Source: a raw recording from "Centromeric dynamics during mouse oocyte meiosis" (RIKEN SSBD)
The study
Confocal time-lapses of mouse oocytes, concerning SUMO, PIAS ligases, Sgo2 and PP2A at centromeres, and centromeric cohesion. Sgo2 is a shugoshin, a family known from earlier work for protecting centromeric cohesion.

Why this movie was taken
It is one of several recordings of oocytes expressing Sgo2-SunTag, apparently made to follow Sgo2 in living oocytes; the record does not say what this one was chosen to show. No drug or other treatment is mentioned, and genotype and strain are not given. Left: fluorescence, Sgo2-SunTag in green and H2B-mCherry (chromosomes) in magenta, a maximum projection of 10 planes 2.5 µm apart, so depth is lost and objects at different heights can overlap. Right: transmitted light, middle plane only. 141 frames, about 2.1 min apart, 0 to 293.9 min; time zero is the start of the file, and the meiotic stage there is not recorded. Field 30 µm, 0.085 µm per pixel; chromosomes can lie outside it. Jumps of the whole field are probably microscope re-centring. Images are smoothed, gamma 0.8, with fixed contrast per channel; weak signal may be mostly background, and bleaching is uncorrected. One frame is missing and black.
Question the movie was meant to answer (inferred): where is Sgo2-SunTag relative to the chromosomes, and do its location and brightness change over the recording?

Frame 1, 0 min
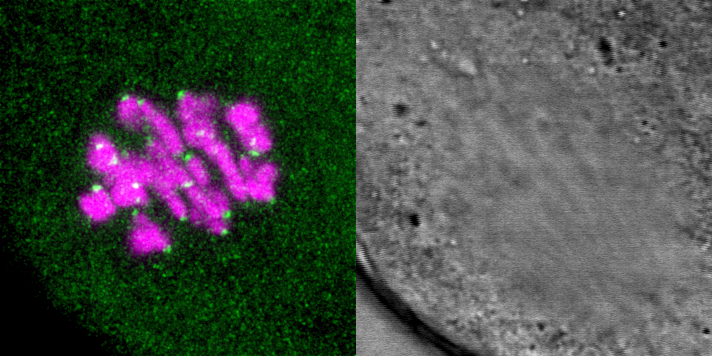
This is a mouse oocyte in meiosis, with condensed chromosomes and a shugoshin, Sgo2, marked at their centromeres. In meiosis I, homologous chromosomes are held together as bivalents by crossovers and by cohesin along the sister arms. From earlier work, separase cleaves arm cohesin at anaphase I so that homologues part, while Sgo2 recruits the phosphatase PP2A to keep centromeric Rec8 cohesin dephosphorylated and resistant to cleavage, so sisters stay paired until meiosis II (PMC5612927). The recording asks where Sgo2 sits and whether that changes as the oocyte proceeds.

The chromosomes are compact, separate in places and gathered in one group, with no sign of division into two sets. Several are elongated along a shared direction, and some carry Sgo2 foci at opposite ends. Mouse centromeres lie near chromosome ends, so this fits bivalents whose homologous centromeres are being pulled apart by the spindle. Transmitted light is compatible with that: the chromosomes lie in a granule-poor zone, probably the spindle, although the faint streaks in it are partly the chromosome rods themselves rather than spindle fibres. The oocyte is therefore probably in prometaphase or metaphase I, though the stage is unrecorded. Foci apparently inside chromatin may be projection overlap. The diffuse cytoplasmic signal could be unbound Sgo2, free SunTag-binding reporter or background.

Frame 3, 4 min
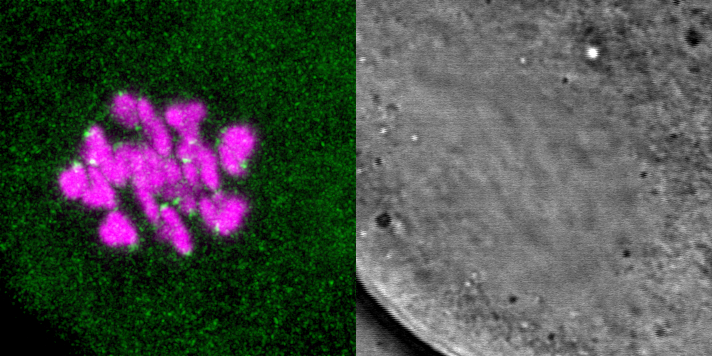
The bivalents are jostling within the spindle while homologues stay joined, which favours prometaphase I or early metaphase I over anaphase. In four minutes neighbours change position relative to one another, beyond any shift of the whole field. One elongated bivalent at the group's edge now stands clear of the others, with Sgo2 foci at its two ends, along the axis shared by the other rods. This strengthens the reading that its homologous centromeres are under opposing pull. Others look rounder or merged, probably because they tilt or overlap in projection.

The movement probably comes from kinetochore microtubules and motors pushing and pulling chromosomes. In mouse oocytes, other work shows that attachments are often made and corrected repeatedly before stable biorientation. The microtubules themselves are unlabelled here.

Sgo2 remains as small foci, mostly at chromosome ends. Several look fainter than at the start, but changing depth, bleaching or noise could explain this, so loss of Sgo2 cannot be inferred.

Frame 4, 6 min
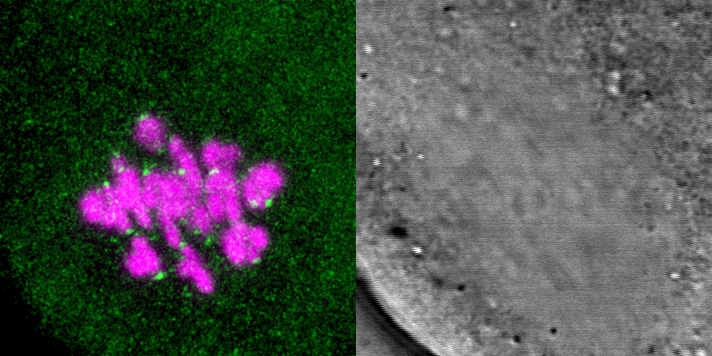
The spindle is still adjusting individual bivalents without parting their homologues. The chromosome group and surrounding granules shift together, mostly parallel to the nearby cortex, so that displacement is whole-oocyte movement or re-centring rather than chromosome migration. Beyond it, the outlying rounded chromosome farthest from that cortex has moved roughly a micrometre away from its elongated neighbour, along the shared axis. It carries weak Sgo2 foci at opposite sides, so it is probably a bivalent not yet settled between the poles. A bivalent at the opposite edge also sits slightly farther out, and a lobed mass near it has changed shape, perhaps by turning or overlapping differently. Uneven pulling on kinetochores could produce this, which fits prometaphase.

Sgo2 still marks chromosome tips, and the focus on the triangular chromosome nearest the cortex is now clearer. That weakens the case for steady fading noted at 4 min; changing depth or noise is likelier, though new Sgo2 binding cannot be excluded.

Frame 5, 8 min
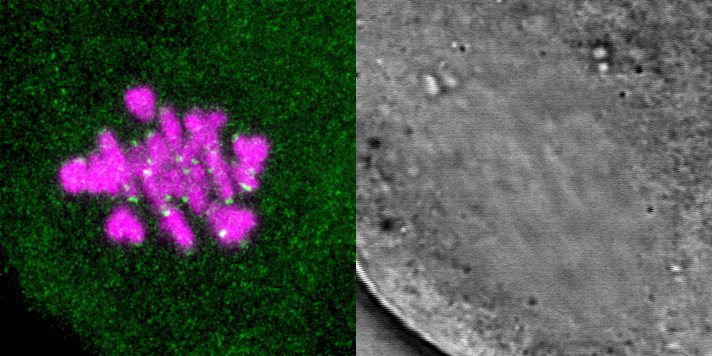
The spindle keeps reorienting individual bivalents while homologues stay joined, as expected in prometaphase I. Chromosomes and granules again drift together along the cortex, so most of the displacement belongs to the oocyte or stage. Relative to its neighbours, though, the elongated bivalent on the cortical side has moved inward by roughly a micrometre. The rounded mass farthest from it along the group's long direction now looks lobed and stretched, with Sgo2 at opposite ends, as though it has turned side-on. More central rods can also be resolved, roughly parallel to one another, as expected if they share a spindle axis. Kinetochore pulling probably drives these changes, but a shift in depth could reveal rods already aligned.

Sgo2 now appears as several foci among the central chromosomes, plausibly centromeres of overlapping bivalents. The cortical-side triangular chromosome has lost its bright focus, while its lobed neighbour shows a new one. Such opposite changes in two minutes suggest centromeres moving between widely spaced planes, and make the new binding considered at 6 min less likely.

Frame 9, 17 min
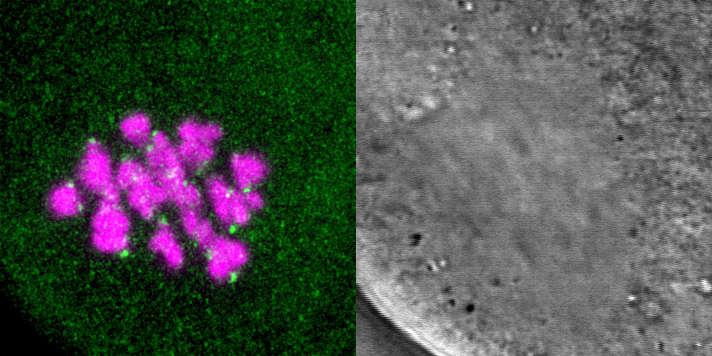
The spindle is still moving bivalents back and forth, with no separation into two sets, which is more like prometaphase I than a settled metaphase plate. The outlying rounded chromosome, seen moving away at 6 min, is back against the group by 10 min and stays near it, so that excursion was reversible, perhaps an oscillation or corrected attachment.

Around the group's edge, a compact chromosome separates early from its lobed neighbours. The triangular chromosome and the lobed mass beside it come into contact at about 15 min, then look like one larger body. Both changes could involve turning or overlap in projection, as could the shortening of the central rods at the end.

Sgo2 persists at tips and comes back on the triangular body, supporting changing depth or orientation rather than loss. Its foci at outer and inner ends fit centromeres facing opposite poles, though not every bivalent shows both. Chromosomes and cortex shift together, so spindle migration is not evident.

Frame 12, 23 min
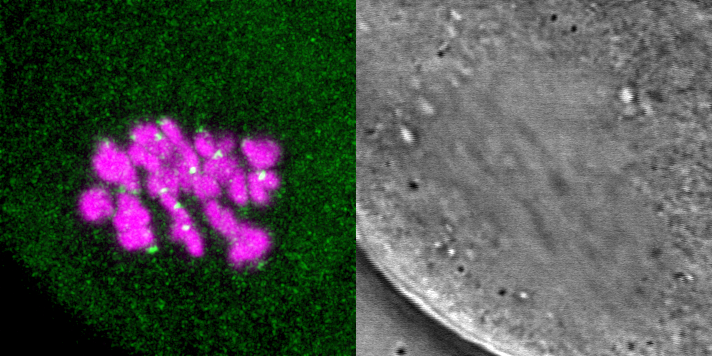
The spindle is drawing a few outlying bivalents in and aligning more of them with its axis, which looks like congression towards a metaphase I plate rather than homologue separation. The rounded chromosome at the end of the group lies apart at 17 min and has drawn in against its neighbours by 21 min, and by 23 min the group is about a micrometre shorter along the rods, although its projected area barely changes. Several bivalents now appear as parallel rods, one near the cortical side having lengthened within two minutes, by stretching or by tilting into view. Congression is not settled, since the large mass at the opposite end pulls clear at 19 min, then regains contact with its neighbour.

Sgo2 persists as compact foci, several bright ones now lying over chromatin. Centromeres brought into overlap probably explain this better than recruitment, because the focus at one bivalent's outer tip weakens at 21 min and returns two minutes later, and the foci as a whole are no brighter than at the start.

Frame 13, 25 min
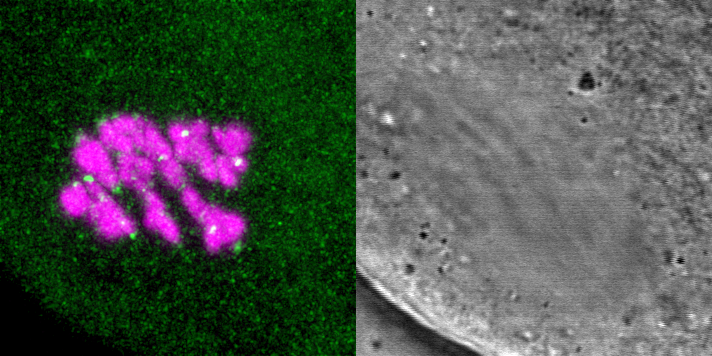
The spindle keeps aligning bivalents along its axis, with homologues still joined, so congression continues without anaphase. The broad bivalent next to the compact chromosome on the cortical side has turned or stretched into a tapered rod. Sgo2 now marks both ends: a brighter focus has appeared at the inner tip, and the outer-tip focus remains but is smaller. This is the arrangement expected if homologous kinetochores are pulled towards opposite poles, though overlap with a neighbour's centromere is possible. The compact chromosome has closed the gap to this rod. Fine streaks run beside the rods, but some follow the chromosomes themselves, so spindle fibres cannot be claimed from them.

Two bright Sgo2 foci on the central rod have almost disappeared, while one now appears on the large mass farther along the group. With planes 2.5 µm apart, small centromeres tilting between planes probably explain this better than rapid unloading and rebinding. The chromosomes, granules and cortex shift mostly together, and the granules in focus have changed, so spindle migration cannot be inferred.

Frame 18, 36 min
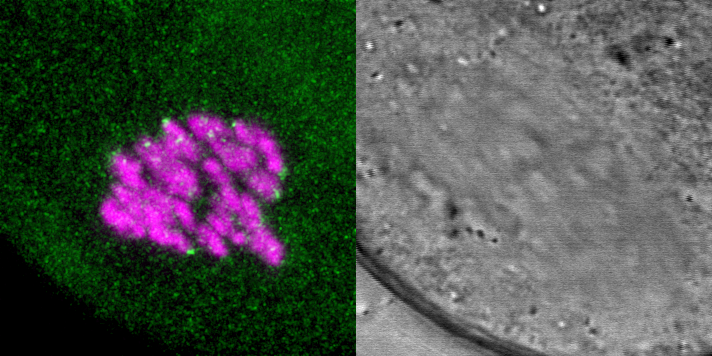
The spindle stretches the bivalents into parallel rods, then their chromatin changes abruptly, which may be the start of anaphase I. Up to 34 min this is biorientation advancing: broad, overlapping bodies become long rods along one axis, and the outlying mass hangs at 31 min from a thin strand, as expected if kinetochore pull is resisted by arm cohesion. Between 34 and 36 min the group breaks up into more numerous, smaller lobes with lower H2B signal and gaps through its middle.

Homologues beginning to part after arm cohesin cleavage would explain this, but two separate sets are not yet visible, so stretched or tilted bivalents in metaphase remain possible. Clear poleward separation would decide it.

Sgo2 foci are still present in number at 36 min and lie mainly on the two pole-facing edges, which places centromeres outermost, under opposing pull. The brightest are only slightly dimmer than the faintest frames of the past half hour, so a real loss cannot yet be told from depth and noise.

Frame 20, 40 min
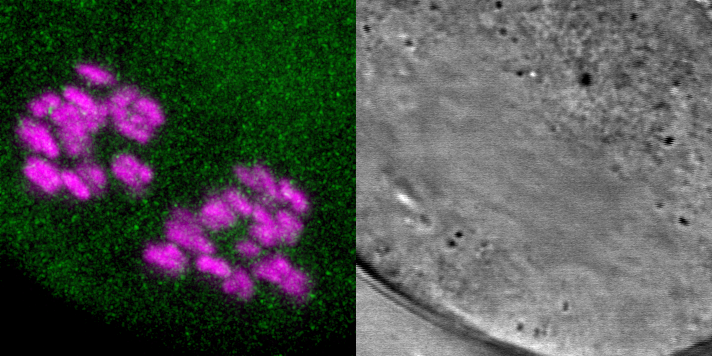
The oocyte has entered anaphase I: homologues have parted into two sets. This settles the doubt at 36 min, when the break-up was probably the first step. At 38 min chromatin still bridges the loosened group, but by 40 min a chromatin-free gap separates sets whose centres lie roughly 15 µm apart, some 7 µm more than the halves of the group two minutes before. Such near-synchrony fits separase cleaving arm cohesin throughout, with kinetochore pull and spindle elongation then driving separation. The rods and the line between the sets lie some 20-25° from the direction in which the bivalents were stretched until 36 min, so the spindle probably turned or tilted as anaphase began. One body trails slightly on the inner side of one set, but none remains midway. Streaks between the sets are probably midzone microtubules.

Sgo2 foci drop clearly at 38 min and are almost gone from both sets at 40 min, while H2B stays bright and the diffuse cytoplasmic signal holds. The loss therefore accompanies homologue separation. Its presence on both sets makes depth alone unlikely and favours genuine release or degradation, although movement blur could contribute. Some bodies look two-lobed, as paired sisters might, but centromeric cohesion cannot be judged here.

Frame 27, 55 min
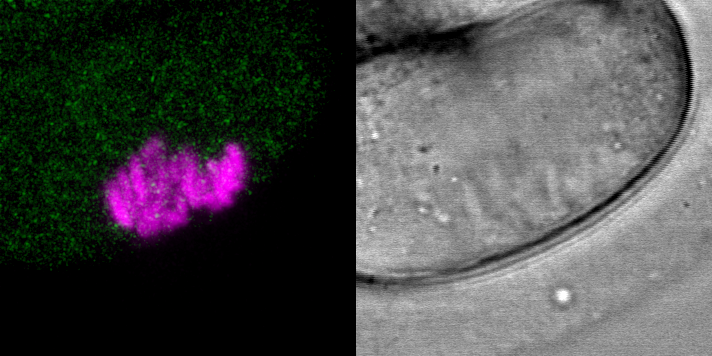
The oocyte is completing anaphase I and pinching off what is probably the first polar body. A cortical bulge encloses one homologue set by 42 min, and a furrow cuts in beside it, between the two sets. Separation continues well past the first gap: the sets' centres move on from roughly 15 to about 25 µm apart by 46 min. Spindle elongation and cortical outgrowth probably drive this, while an actomyosin ring, unlabelled here, would close the furrow. Abscission is not visible.

The chromosomes first lie as parallel rods. By 55 min the polar-body set has packed into a bright, nearly continuous mass close to the cortex, as in telophase, though tilt may add to the overlap. The oocyte set has left the field by 52 min.

Sgo2 shows only isolated weak specks on either set while visible, with no lasting recovery. This supports sustained loss after anaphase onset over movement blur, but not complete absence.

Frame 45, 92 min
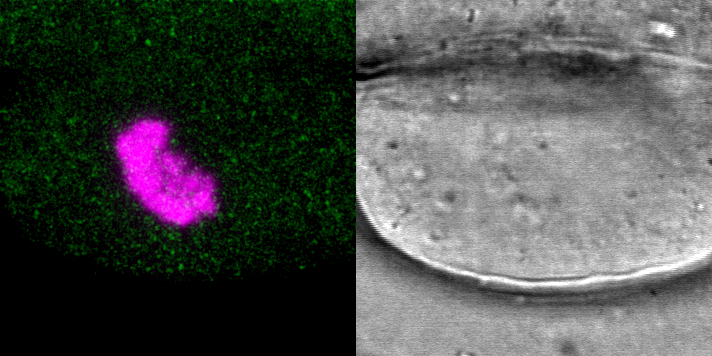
The oocyte's probable polar-body homologue set finishes telophase packing, then turns as a unit inside its compartment. By 61 min the rods have drawn together into a bar lying against the cortex, and by 73 min most gaps between them have closed, so compaction comes first and fast. A dim centre at 67-73 min suggests a tilted ring or curved plate, as chromosomes arranged around spindle remnants might form. The intact mass then swings by roughly 50° and ends several micrometres from the cortex. Loosening of its cortical or microtubule anchorage probably allows this, though rotation of the whole compartment contributes.

The compartment's outline becomes more rounded, and dark folds, probably the cleavage boundary, persist opposite its outer cortex. Complete abscission cannot be confirmed.

Sgo2 regains no stable foci on this chromatin, only specks like those in the cytoplasm, so its loss persists for about 50 minutes. Since the oocyte's own set remains unseen, this says nothing about Sgo2 there as meiosis II approaches.

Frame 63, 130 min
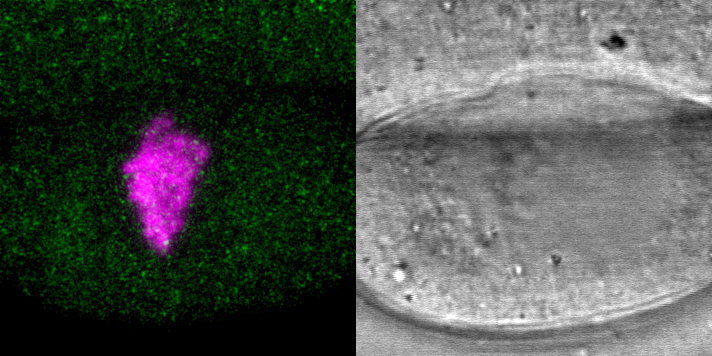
The probable polar-body chromosomes loosen from their telophase mass into separate bodies, then appear edge-on and begin to open again, as if this compartment were attempting meiosis II alongside the oocyte. From 99 to 111 min the compact bar opens gradually into a rounded array with gaps. By 118 min separate rods and lobes spread over about 12 by 9 µm. This is chromosome individualisation rather than decondensation into a nucleus, because the bodies stay discrete. Between 122 and 126 min the array narrows abruptly to a bar about 10 by 4 µm, and by 130 min it has widened again into a tapered mass. So fast and reversible a narrowing, with little loss of length, is more like a flat or curved array turning edge-on than chromosomes being gathered, although a new spindle drawing paired sisters towards a plate could contribute. Microtubules are unlabelled.

A rounded end comes into view from 105 min, with a continuous boundary against the larger cell. That supports the polar-body identity, but abscission remains unproven.

Sgo2 shows no foci above cytoplasmic specks until about 122 min. From 124 min a few lie over chromatin, and at 130 min, including one near the tapered tip, they clearly exceed the cytoplasm's. Weak reloading in this compartment is therefore likely.

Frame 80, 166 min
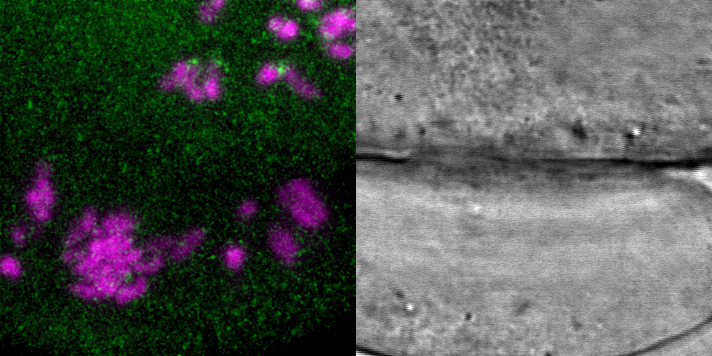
The probable polar body's chromosomes are dispersing, whereas those on the oocyte side of the boundary have come back into view carrying Sgo2. The tapered mass becomes a rounded array by 136 min, much as a plate turning face-on would. By 143 min separate bodies cover about 20 by 12 µm. They keep spreading along the compartment's long axis, beyond the field by 153 min, and many become parallel rods beside similarly directed striations. A disorganised spindle could draw them apart this way; premature sister separation is possible but cannot be counted here. By 166 min one clump sits among scattered bodies, though the field has also moved.

The oocyte-side chromosomes, first glimpsed at the field's edge at 143 min, are discrete and probably in prometaphase II. From 164 min Sgo2 forms foci on several, one where two lobes meet, plausibly a dyad's joined centromeres. The polar-body set carries a few weak foci, above the cytoplasm's specks until about 153 min and only occasional afterwards. Because both sets share this image and their H2B signal is similar, neither bleaching nor depth alone readily explains the contrast. It suggests that Sgo2 was retained or reloaded mainly in the oocyte, perhaps helped by its larger cytoplasmic supply.

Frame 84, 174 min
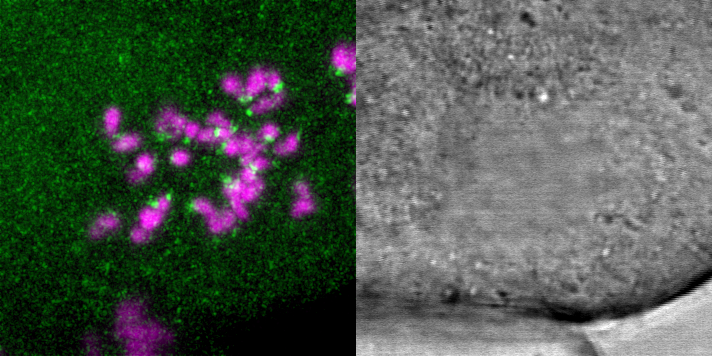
The oocyte has entered a prometaphase II-like state, with chromosomes individualised but not yet gathered on a plate, and Sgo2 is back at their centromeres. As the field moves off the polar body, most of the oocyte's set comes into view: discrete rods and lobed bodies spread over almost 20 by 15 µm, with a few more at the field's edge, in a granule-poor zone that probably holds the new spindle. Between 172 and 174 min, several bodies shift by about a micrometre relative to one another while the layout persists, consistent with early kinetochore pulling and no anaphase II.

Sgo2 forms compact foci at many chromosome tips and where lobes meet. One body carries two close foci at the same end, plausibly the sister centromeres of a dyad. Since Sgo2 almost vanished from both sets at anaphase I, reloading after 52 min now seems likelier than the retention allowed at 166 min. The polar body is not wholly without it, as its clump shows a couple of foci at 168 min. The apparent brightening here may only reflect better positioning. Bodies without foci could be out of plane, and overlap prevents a count that would exclude separated sisters.

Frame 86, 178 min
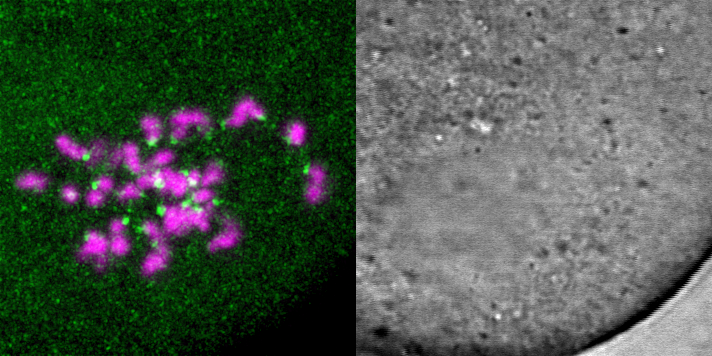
The oocyte's chromosomes remain in a prometaphase II-like state, now with many Sgo2-marked centromeres facing into the group and chromatin extending outward. Above and below the centre, and on the two bodies farthest to one side, compact foci often sit on the tips or edges facing inward. In mouse oocytes, other work describes prometaphase chromosomes surrounding the spindle with kinetochores inside and arms outside. That could explain this pattern, but the spindle is unlabelled and several central foci have no clear orientation.

The central chain of chromatin rearranges by 178 min into denser clusters, with neighbours rotating or shifting by a micrometre or more beyond the field's own shift. Kinetochore pulling probably drives this, but no plate forms and no sets separate. With the outliers included, the set spans roughly 26 by 13 µm.

Sgo2 persists in all these frames, supporting stable association. One bent body carries foci at both ends, but overlap could mimic separated centromeres.

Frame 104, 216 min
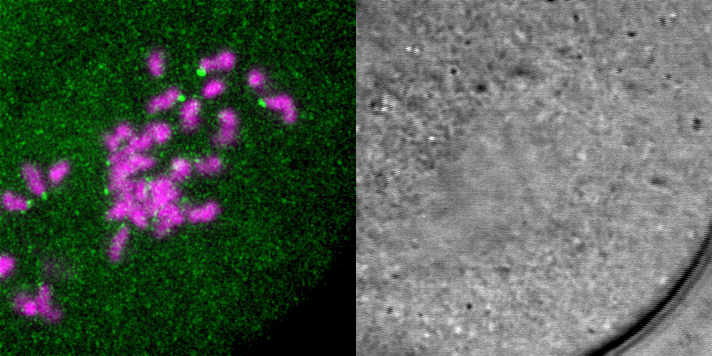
The oocyte is still trying to congress its chromosomes in a prometaphase II-like state, and nearly 40 minutes have not produced a stable plate. The central chromosomes crowd together from 191 min and by 197-204 min form an irregular band, with several left far out on both sides along the clear zone. That looks like a partial plate with chromosomes still near the poles, perhaps from uncorrected attachments. By 210 min the band has opened into a looser array with gaps, and at 216 min it is dense again, with rods scattered beside it. Some of this could be the array turning in projection. No two matching sets separate, so anaphase II is not supported.

Some outlying lobes meet in a V at an inward-facing Sgo2 focus, as expected of dyads joined at their centromeres with splayed arms. Separated sisters elsewhere cannot be excluded.

The brightest Sgo2 foci have dimmed by roughly a fifth between 174-185 and 200-210 min, while H2B and the diffuse cytoplasmic signal hold, so bleaching is an unlikely cause. At 216 min several outliers are still bright and the central mass is weak. Tension-linked redistribution is possible, but overlap and depth within the crowded centre could also explain it.

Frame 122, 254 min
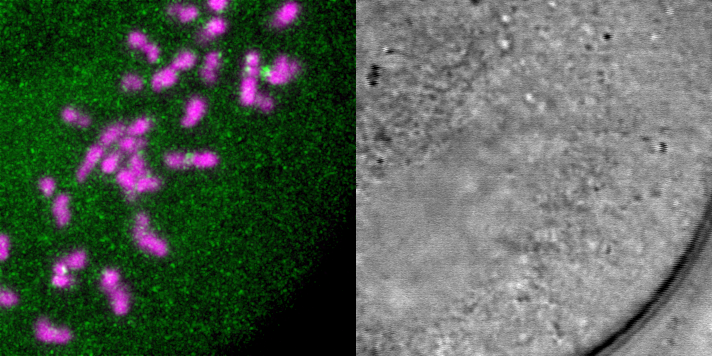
The oocyte's partial plate comes apart, with chromosomes leaving it for both ends of the probable spindle. The central band stays crowded through 229 min, loosens at 235 min and is reduced to a small cluster by 241-254 min. Discrete bodies now spread along the granule-poor zone over at least 30 µm, beyond the field. This gradual, uneven scattering lacks the synchrony of anaphase I and leaves no two sets.

At 254 min, about 20 separate bodies lie outside the cluster, which holds several more. A normal mouse oocyte keeps 20 dyads, so some sisters have probably separated, which would explain why they cannot hold a plate; dyads with faint connections or an abnormal chromosome number remain possible. Spindle disorganisation could contribute.

Some cohesion probably survives: Sgo2 marks the middle of a straight two-lobed body, as in a dyad with joined centromeres and opposed arms. Foci persist at other tips but many bodies lack them. Sgo2 presence therefore does not prove that cohesion is protected throughout.

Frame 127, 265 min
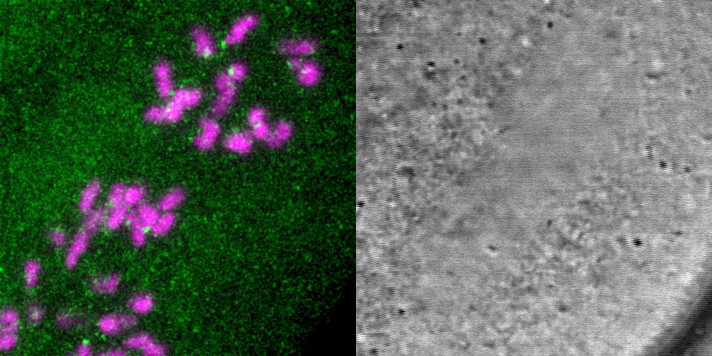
The oocyte's chromosomes are sorting into three groups rather than dividing into two: a central cluster and one scattered set towards each end of the probable spindle. At 260 min a body still lies between the cluster and one polar group, but by 265 min a gap of about 4 µm is clear. The cluster has gained bodies, so the dispersal described at 254 min was partly reversible. Failed or unstable attachments could pull chromosomes poleward while others congress; anaphase II remains unsupported.

The straight dyad with mid-body Sgo2 apparently folds into two side-by-side lobes by 256 min, then joins the cluster's edge still paired. Its sisters probably remain joined. About 40 lobes can be picked out across the groups, which is what 20 dyads with splayed arms would give, so the lobes alone do not show that sisters have separated elsewhere. The small, lone bodies at 254 min remain the better hint.

Sgo2 persists at tips, including between two rods meeting in a V. At 260-262 min a focus also caps a long, thin rod leaving the cluster, plausibly a centromere leading poleward.

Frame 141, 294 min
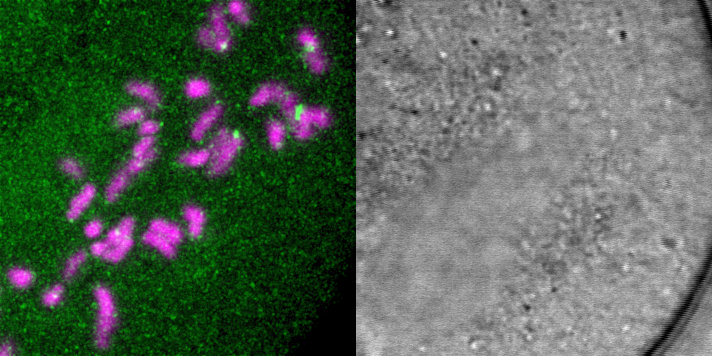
The oocyte's three-group arrangement breaks down, so the recording ends with chromosomes scattered along the probable spindle and neither a stable plate nor anaphase II. Two rods bridge the gap between the cluster and the polar group nearer the cortex by 269 min, and the gap reopens by 275 min. The sorting described at 265 min was therefore transient. The cluster aligns as parallel rods at 275-283 min, alongside faint striations, then by 290 min unravels into a chain, leaving only small clumps at 294 min. Kinetochores probably keep pulling on chromosomes that cannot biorient, as single sisters would. Several lone rods, some with one terminal Sgo2 focus, fit separated sisters, though tilted dyads could mimic them.

Sgo2 persists at tips, including bright foci where several lobes meet at 275 and 294 min. These could be joined or merely crowded centromeres. Without the synchronous loss seen at anaphase I, Sgo2 gives no sign that anaphase II has begun; mouse eggs normally arrest at metaphase II. Its presence here still does not demonstrate intact cohesion.

